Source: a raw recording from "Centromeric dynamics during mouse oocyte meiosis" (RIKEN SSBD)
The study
A collection of confocal time-lapses of mouse oocytes in meiosis, on SUMO, PIAS ligases, Sgo2 and PP2A at centromeres, and on centromeric cohesion.

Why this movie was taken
The file name suggests a localization series for Fig. 1B; the collection also has other PIAS1 movies and PIAS2 and PIAS4 movies. One oocyte expresses mEGFP-PIAS1; no other treatment is stated. Left: fluorescence, maximum projection of 17 planes 1.5 µm apart; green is mEGFP-PIAS1, magenta is unnamed but probably H2B-mCherry (chromosomes). Right: transmitted light, middle plane only. 0.128 µm per pixel, field 33 µm; 220 frames about 2.99 min apart, 0 to 655.8 min. The meiotic stage at the first frame is not recorded. 119 frames are missing and black, so changes may fall in gaps. The projection hides depth: overlapping colours need not be at the same place. Contrast is fixed per channel for this movie, with smoothing and gamma 0.8, so weak green may be mostly background; bleaching is uncorrected. Jumps of the whole field are probably the microscope re-centring. The recording was not chosen for what it shows and may be uneventful.

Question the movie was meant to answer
Where is PIAS1 relative to the chromosomes in the oocyte, and does its distribution change over time?

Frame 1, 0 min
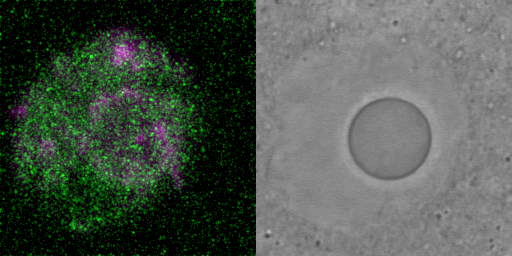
This is a fully grown mouse oocyte still arrested in prophase I, with its nucleus, the germinal vesicle, intact. The smooth, granule-free nucleoplasm, about 23-25 µm across, holds a single large nucleolus of roughly 10-11 µm, while organelle-rich cytoplasm lies outside. The chromatin marker, probably H2B-mCherry, forms a partial rim around the nucleolus, with further patches and a short strand elsewhere in the nucleus. These are decondensed bivalents, some gathered on the nucleolar surface, as is typical of oocytes nearing competence to resume meiosis.

In other work, Cdk1 activation dissolves the envelope and nucleolus; the bivalents then condense and align on a spindle, and separase cuts arm cohesin at anaphase I, while Sgo2-PP2A protects centromeric cohesin. PIAS1 is a SUMO E3 ligase that promotes attachment of SUMO to nuclear and chromosomal proteins. The experiment asks whether it sits on chromosomes or centromeres, and when.

For now mEGFP-PIAS1 is enriched throughout the nucleus and much weaker in the cytoplasm, as expected if it is imported and retained. It appears somewhat depleted over the nucleolus, and it does not trace the chromatin. The scattered bright specks extend outside the nucleus too, so they are probably detector noise rather than PIAS1 foci.

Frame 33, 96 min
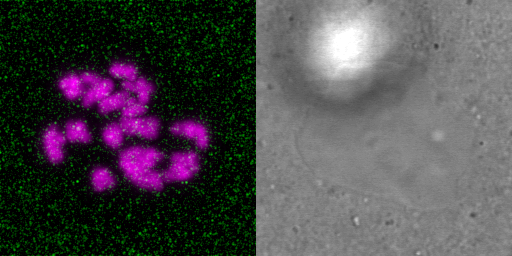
The oocyte has resumed meiosis: its germinal vesicle has broken down and its chromosomes have condensed. mEGFP-PIAS1 began to leave the nucleus before the nucleolus dissolved: nuclear signal had slipped by roughly a fifth at 36-42 min and by about half at 54 min, while the nucleolus was still a full-sized sphere. By 63 min that pool was gone and the nucleolus had dissolved, leaving at most a ring about 3 µm wide, possibly a remnant, so breakdown is dated to about 1 h. Rising Cdk1 activity probably drove both changes. The bivalents were then still a tangled mass; by 96 min they have shortened into separate, compact bodies, not yet aligned, within a zone still free of large organelles. Histone marker brightening fits this compaction, though new H2B may contribute.

A gradual loss ahead of nucleolar dissolution fits an envelope that turns leaky before it disappears. The cytoplasm is probably some 30-fold larger, so dilution could drop PIAS1 to background; degradation or bleaching could add to this. Specks over the bivalents resemble those elsewhere, so PIAS1 shows no clear chromosomal or centromeric retention, although a weak bound pool could be missed. The faint remaining signal is lower in the former nuclear area than in the cytoplasm around it.

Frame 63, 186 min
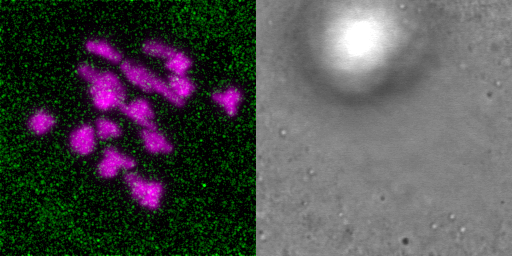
The oocyte has moved into prometaphase I, and its bivalents are probably now under spindle forces. By 156 min they had spread over about 27 µm, with several in the middle drawn into parallel rods some 6-7 µm long. By 186 min most lie in a loose band, although at least two remain outside it. A shared stretch direction suggests that homologous centromeres are being pulled toward opposite poles while arm cohesion holds the pairs together. Microtubules are unlabelled, so this is an inference. The faint boundary around the former nuclear area at 96 min is gone by 156 min.

mEGFP-PIAS1 still forms no paired foci at bivalent ends, where homologous centromeres should lie under tension. Specks over chromatin cannot rule out weak, diffuse binding, or bleed-through. The faint signal has risen in the surrounding cytoplasm and is about twice as strong there as around the chromosomes. This dim zone continues the one seen over the former nuclear area at 96 min, before the bivalents were stretched, so it need not reflect exclusion from a forming spindle. Autofluorescent organelles kept out of the area would give the same pattern.

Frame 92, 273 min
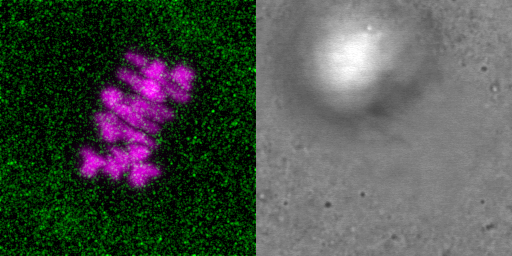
The oocyte is gathering its bivalents into a metaphase I-like plate, about 3.5 h after germinal vesicle breakdown. The outlying bivalents had joined the main group by 216 min, leaving it about 17 µm wide with a gap across the middle. That gap had closed by 243 min. One stretched bivalent still stuck out at 258 min, but by 273 min the band is only about 9-10 µm wide and some 18 µm long.

Most rods now lie side by side across the band, which fits homologous centromeres pulled toward opposite poles of an unlabelled spindle. No homologues have separated, so arm cohesion still appears to resist that pull. Plate edges remain ragged, so some kinetochore attachments may still be correcting, as is common in mouse oocytes.

mEGFP-PIAS1 shows no recruitment accompanying alignment: specks over chromatin form no paired centromeric foci. The dim zone persists on both flanks of the plate, consistent with exclusion from the spindle region, though autofluorescent organelles kept out of it would look similar.

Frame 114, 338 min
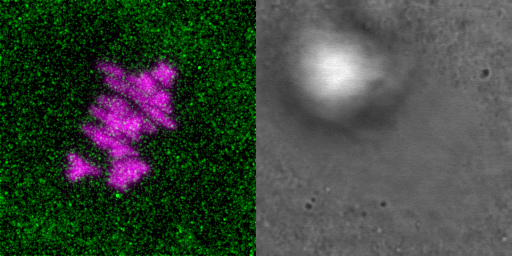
The oocyte holds its bivalents under tension in metaphase I without moving on to anaphase, and alignment remains incomplete. Rods still run side by side across the plate, and no homologues have parted, so arm cohesion still appears to hold. At roughly 4.5-5 h after germinal vesicle breakdown this is expected, since mouse oocytes usually need several more hours before separase acts.

The gathering seen at 273 min was not stable. A wedge-shaped bivalent at one end of the plate stood apart by 284 min, touched its neighbours from 293 to 323 min, and is separate again by 335-338 min. Attachments may still be adjusting, but the plate also swung by some 15 degrees and back over this time, and such turning of the spindle could open and close the projected gap.

mEGFP-PIAS1 shows no paired centromeric foci even under sustained tension. One flank of the plate has nearly caught up with the chromosomes, while the flank over which the large refractile droplet in transmitted light lies stays clearly dimmer. The droplet may displace or shade cytoplasm there, so the dim zone is no longer even around the spindle. The small excess over chromatin still allows weak diffuse binding or bleed-through.

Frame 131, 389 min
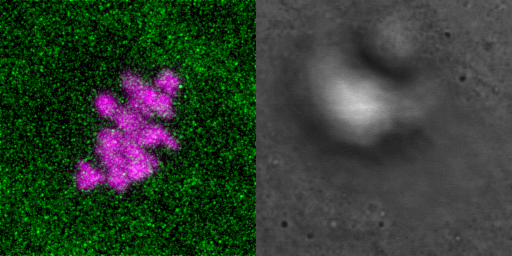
The oocyte is still in metaphase I, with the spindle apparently reorganising the plate without starting anaphase. About 5.5 h after germinal vesicle breakdown, the bivalents still form one tilted group and no homologues have separated, so arm cohesion probably still holds.

The end bivalent that stood apart at 338 min now touches its neighbours, but others protrude from both faces of the plate, so alignment remains imperfect. Many bivalents look shorter and blunter than the earlier parallel rods. Spindle rotation, tilting them toward the viewing axis, could explain this, as could further condensation or changing tension; a projection cannot separate these. The blurred bright body in transmitted light is the rounded droplet that was sharply outlined beside the nucleus at 54 min, now out of focus, and not the spindle.

mEGFP-PIAS1 remains without paired centromeric foci. The single bright speck at one chromosome's edge resembles isolated specks elsewhere. Only the flank on the droplet's side is still clearly dim; the other is now almost as bright as the plate and the outer cytoplasm, which weakens the case for exclusion from the spindle.

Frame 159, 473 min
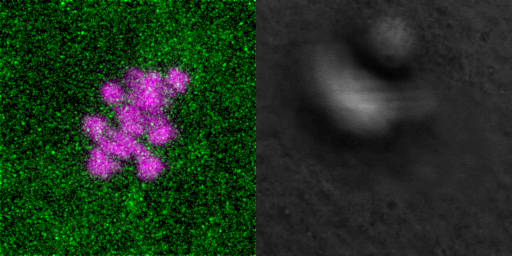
The oocyte remains in metaphase I, but its plate has loosened rather than tightened. At 416 and 431 min the wedge-shaped end bivalent again stood apart, and parallel rods at 431 min show that bivalents were still stretched across the plate. The wedge had drawn in against its neighbours by 443-449 min and no longer stands apart. By 473 min rounded bodies protrude from both faces, some joined to the middle by chromatin. The group is slightly shorter and broader, roughly 12 µm across.

Spindle rotation or renewed attachment correction could explain this. Early anaphase I is possible at about 7 h after germinal vesicle breakdown, but chromatin still fills the middle and no two sets have formed, so homologue separation cannot be claimed. The loosening itself fell in the unrecorded stretch between 449 and 470 min.

mEGFP-PIAS1 forms no consistent paired centromeric foci. Pale specks over chromatin seem more noticeable because the cytoplasmic signal has risen overall; the histone signal has not dimmed, and the chromosomes are hardly brighter than the flank away from the droplet. That flank now equals the outer cytoplasm, so the earlier dim zone survives only on the droplet's side.

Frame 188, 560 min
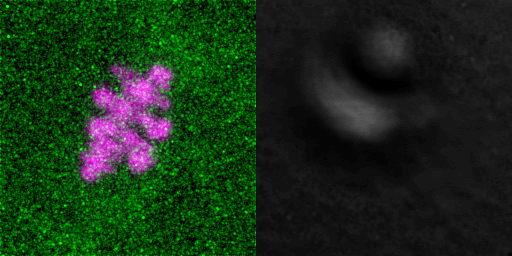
The oocyte is still holding its bivalents in metaphase I, so the loosening seen at 473 min was not the start of anaphase. Nearly 90 minutes later, far longer than homologue separation normally takes, chromatin still bridges the middle and no two sets have formed. The bivalents drew closer from 485 to 515 min, and at 545 min several again appeared as parallel rods across the plate. By 560 min gaps have reopened between the bodies protruding from both faces. This back-and-forth suggests bivalents shifting under spindle tension while arm cohesion holds, although spindle rotation would also change the projected gaps.

At about 8.4 h after germinal vesicle breakdown, anaphase is due but not clearly overdue: three sibling oocytes expressing the same fusion separated their homologues at about 7.4-8.5 h. The movie cannot show whether the spindle checkpoint is delaying separase.

mEGFP-PIAS1 still shows no paired centromeric foci, and bright specks at chromatin edges at 545 min do not persist as a pattern. The cytoplasmic haze is about a fifth stronger than at 473 min, perhaps from continued mEGFP-PIAS1 synthesis or autofluorescence. The chromosomes are only marginally brighter than the cytoplasm touching them, so any bound pool is still small.

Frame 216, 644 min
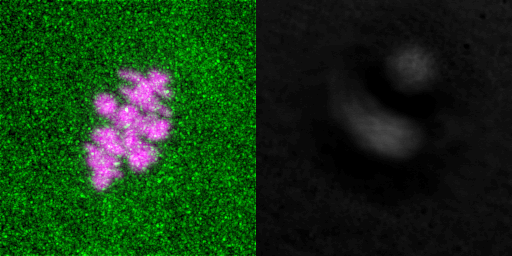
The oocyte is still in metaphase I nearly 10 h after germinal vesicle breakdown, with no homologues separated. Its plate has not been still: the gaps open at 560-584 min had closed by 599-608 min, the group became narrower and turned by 10-15 degrees around 614-623 min with rods again visible across it, and by 644 min it has turned back with the gaps reopened. Chromatin joins the middle throughout, so bivalents keep shifting, or the spindle keeps rocking, while arm cohesion holds. Three sibling oocytes with the same fusion separated homologues by about 8.5 h, so this one is late. Checkpoint signalling from imperfect alignment or some other fault in this cell could contribute; neither imaging nor the tagged proteins prevented anaphase in the siblings.

The few compact mEGFP-PIAS1-channel foci on or beside chromosomes are no more numerous or brighter than specks in earlier frames, so they are probably noise. They do not form pairs at opposite bivalent ends. What has changed is the diffuse signal: the cytoplasmic haze is about a third stronger than at 560 min, and from about 623 min the chromosomes become visibly brighter than the cytoplasm touching them, by over a tenth at 644 min. A weak pool of PIAS1 may be gathering on chromatin. The histone signal rose too little for bleed-through to explain this easily, but uneven overlying cytoplasm could contribute.

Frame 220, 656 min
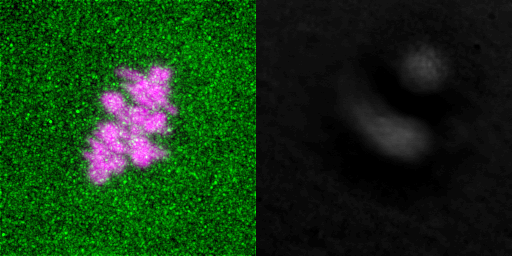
The oocyte ends the recording still in metaphase I, about 10 h after germinal vesicle breakdown, with no anaphase captured. Its bivalents have shifted only slightly in 12 minutes: the rounded body on one face remains linked to the plate by chromatin, and a body on the opposite face now tapers outward. That taper could be a centromeric end pulled poleward, or just a bivalent turning in projection. No two chromosome sets have formed, so arm cohesion probably still holds; why anaphase has not begun remains untested.

The compact mEGFP-PIAS1-channel foci noted at 644 min have not persisted in place, as expected of noise. The diffuse excess over the chromosomes has persisted, still a little over a tenth above the cytoplasm touching them. In a sibling oocyte with the same fusion, PIAS1 likewise started to gather faintly on bivalents some 45 min before homologues parted, then formed bright compact foci on chromosomes after anaphase I. The excess here could be such a beginning, but no foci resolve.

Overall, PIAS1 was concentrated in the prophase nucleus, dispersed around nuclear breakdown, and showed no detectable centromeric foci through metaphase I, with at most a weak, diffuse chromosomal signal at the end.

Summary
A prophase oocyte keeps its chromosomes inside a germinal vesicle. In other work, Cdk1 activation dissolves this nucleus, and arm cohesin then holds homologues together against spindle pull until separase acts. Here, the nucleus was intact at 0 and 15 min, with mEGFP-PIAS1 concentrated in the nucleoplasm. By 54 min about half of that PIAS1 had gone while the nucleolus was still full-sized; by 63 min PIAS1 had dispersed and the nucleolus had dissolved, apart from a possible remnant. The bivalents became separate compact bodies by 96 min, spread and stretched through prometaphase at 156-186 min, and gathered into a ragged plate by 273 min. A bivalent at the plate's end repeatedly parted from and rejoined the group until about 430 min; afterwards gaps between bivalents kept opening and closing to the end. No homologues had separated by 656 min, about 10 h after nuclear breakdown, so arm cohesion probably held throughout. Spindle forces are inferred, because microtubules were unlabelled.

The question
The movie answers this partly. PIAS1's distribution clearly changes: it is enriched in the nucleus without tracing the chromatin at 0 min, falls before the nucleolus dissolves, and is gone by 63 min. Escape through a leaking envelope and dilution probably explain this, though degradation or bleaching could contribute. From 96 to 656 min PIAS1 forms no persistent paired foci where centromeres should lie, as the 186, 389 and 560 min frames show. From about 623 min the chromosomes are slightly brighter than the cytoplasm touching them, which may be weak binding. Anaphase and meiosis II were not captured. Two sibling oocytes from the same series that reached them show bright compact PIAS1 foci on the chromosomes after anaphase I, so the absence of foci here describes metaphase I, not all of meiosis.

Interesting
1. Late signal on the chromosomes. A diffuse excess of a little over a tenth appears at 623-656 min. In one sibling PIAS1 began gathering on bivalents about 45 min before anaphase. Confidence is moderate that the excess is real, low that it is recruitment. Single planes with a kinetochore marker and an mEGFP-only control would test it.

2. Rising cytoplasmic signal and a dim zone. The haze strengthens about fivefold from 96 to 656 min, perhaps because the oocyte keeps translating mEGFP-PIAS1. The area around the chromosomes was dimmer from 96 min, before a plate formed, but by about 420 min only the side beneath a large droplet remained so. Confidence is high for both patterns, low for new synthesis or for spindle exclusion as the cause. Uninjected oocytes, cycloheximide and labelled tubulin would help.

3. Long metaphase I with an imperfect plate. Three siblings with the same fusion separated homologues about 7.4-8.5 h after breakdown; this oocyte had not by 10 h. Unstable attachments may sustain checkpoint signalling. Confidence is high that it is later than those siblings, low for the cause. Mad2 imaging, Mps1 inhibition and kinetochore-microtubule imaging would test it, and a PIAS1 dose series would test for an effect of expression level.

